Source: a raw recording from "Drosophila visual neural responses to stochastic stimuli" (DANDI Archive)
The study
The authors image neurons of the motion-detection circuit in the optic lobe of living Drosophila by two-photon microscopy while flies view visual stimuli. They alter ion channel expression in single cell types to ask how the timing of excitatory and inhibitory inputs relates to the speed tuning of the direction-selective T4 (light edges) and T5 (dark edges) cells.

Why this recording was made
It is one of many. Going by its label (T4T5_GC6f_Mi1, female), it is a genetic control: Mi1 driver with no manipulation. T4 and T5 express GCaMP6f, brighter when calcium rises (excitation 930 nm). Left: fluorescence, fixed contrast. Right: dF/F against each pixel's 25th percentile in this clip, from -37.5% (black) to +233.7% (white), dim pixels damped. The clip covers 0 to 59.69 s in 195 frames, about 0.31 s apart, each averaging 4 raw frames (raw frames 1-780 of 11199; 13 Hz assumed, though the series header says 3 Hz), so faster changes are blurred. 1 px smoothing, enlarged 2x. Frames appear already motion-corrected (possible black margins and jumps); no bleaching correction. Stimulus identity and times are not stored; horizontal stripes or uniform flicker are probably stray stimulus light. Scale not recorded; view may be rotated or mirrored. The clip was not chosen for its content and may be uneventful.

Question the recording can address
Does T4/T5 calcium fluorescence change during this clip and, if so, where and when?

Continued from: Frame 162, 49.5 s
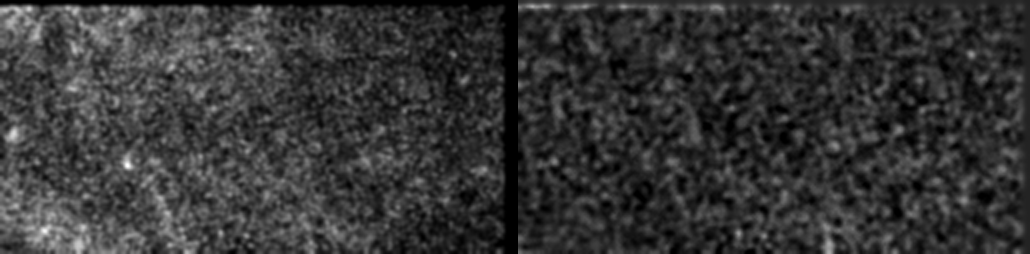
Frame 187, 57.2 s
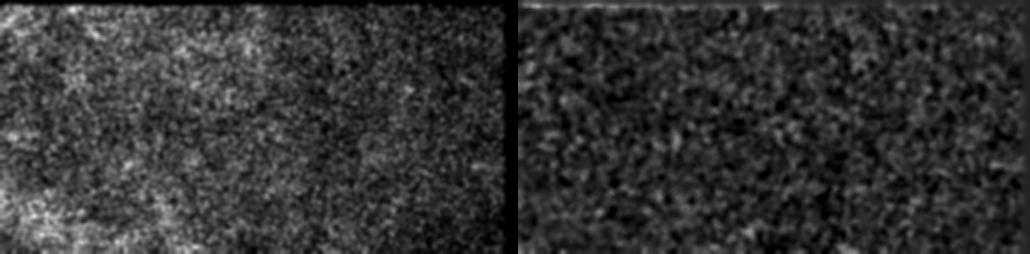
The T4 and T5 neurites stay near resting calcium through these 7.7 s, with no new response. GCaMP6f shows only grain relative to baseline, including along the junction where the third and fourth responses travelled. The small streak at the border of the imaged field does not recruit neighbours and sinks back into the grain, so it was probably not a response.

The background light stays at its low level, so the screen is probably dark and still. The cells were also silent when it seemed bright and still, so neither steady level drives them. With unchanging input, the medulla and lobula neurons that feed T4 and T5 would offer no sequence of signals to compare, and the membrane should remain below threshold.

The isolated punctum and the one at the brighter half's outer border flicker without a clear dF/F rise, so ordinary depth movement again lights no lobes. With onsets so far spaced 10 to 13 s apart, another response would be due around 56 to 59 s.

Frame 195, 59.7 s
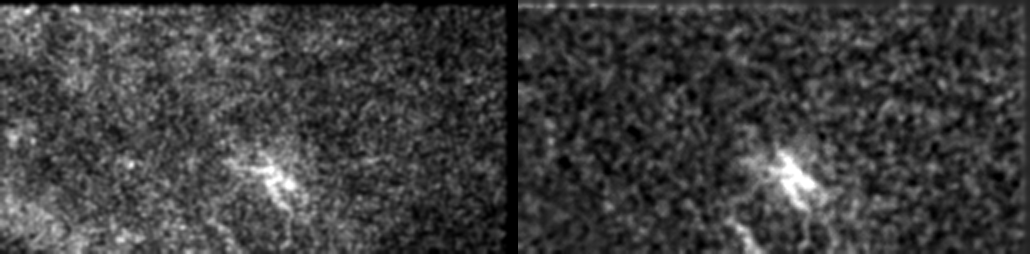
A fifth T4 and/or T5 response begins as the clip ends, and it closely repeats the start of the first. GCaMP6f stays at noise level through 59.1 s apart from a small spot at the border of the imaged field. At 59.4 s a weak, mottled patch rises in the dimmer neuropil near that border. At 59.7 s a branching cluster of neurites saturates dF/F closer to the brighter half, also bright in raw fluorescence, with separate thin processes lit between it and that border. The core and the thin process lie almost where the core and streak lay at 11.7 s, and the step inward runs the same way, opposite to the third and fourth responses.

The same neurites lighting in the same order is hard to ascribe to chance depth movement. The background light has been rising since about 58 s, as it was at 11.4 s, so a light edge crossing the eye in the first direction again is the likelier cause, and T4 the likelier responder. The clip ends before this response can advance further or decay, so whether it completes the earlier route is unknown.

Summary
T4 and T5 neurons compare inputs from neighbouring points in space and, in other work, respond best to light (T4) or dark (T5) edges moving in their preferred direction. Depolarisation admits calcium, which GCaMP6f reports with a lag. Here the neurites were near resting calcium most of the time, with five brief local responses. From 11.1 to 12.9 s, activity passed through successive groups of neurites, joined by a second compartment with a long straight process, and was gone by 13.5 s. A smaller group rose at 23.1 to 23.4 s and faded nearly in place by 24.0 s. A third sweep ran the opposite way, from 33.5 to 34.8 s, along a neighbouring strip. A weak fourth followed that strip from 46.2 to 46.8 s. A fifth, at 59.4 to 59.7 s, repeated the start of the first as the clip ended. A uniform background glow, probably stray screen light, rose around the first, third and fifth responses and fell around the second and fourth. Light and dark edges in turn probably drove them. All times assume 13 Hz.

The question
Answered for where and when. T4/T5 fluorescence changes: local groups of neurites rise well above noise in dF/F and raw fluorescence at 11.7 to 12.9, 23.4, 34.2 to 34.8 and 59.7 s, and weakly at 46.2 to 46.8 s. They lie mainly in the dimmer neuropil and where it meets the brighter half, with a second site near the tissue edge in the first response. The rest of the field stays at noise level apart from the slow glow. Calcium driven by the stimulus is much likelier than depth movement: recruitment is ordered, the 11.7 s pattern recurs at 59.7 s, puncta do not track the responses, and other control flies show the glow and local responses at similar times. The stimulus itself is not recorded, and the movie cannot separate T4 from T5, identify layers or show an effect of genotype.

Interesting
1. The first and third sweeps ran in opposite directions through side-by-side strips that barely overlap. They could be neighbouring lobula plate layers with opposite preferred directions. Confident in the routes, moderately sure of the layers. Test with layer markers and recorded edge directions.

2. The third and fourth responses took the same route in the same direction, but the background was brightening in one and darkening in the other, and the fourth was far weaker. This could be T4 and then T5 in one layer. Low to moderate confidence. Test with T4-only and T5-only drivers and aligned stimulus records.

3. The neurites were silent while the background stayed high (about 15 to 22 and 38 to 44 s) or low, and answered only during transitions. Each active group kept about half its raw rise 0.3 s after its peak and roughly a tenth or less by 0.6 s in the sweeps, within reach of GCaMP6f's off-rate of about 200 ms (PMC5472182). Brief calcium pulses tied to passing edges fit best. Fairly confident. Test with full-field steps and with edges of several speeds.

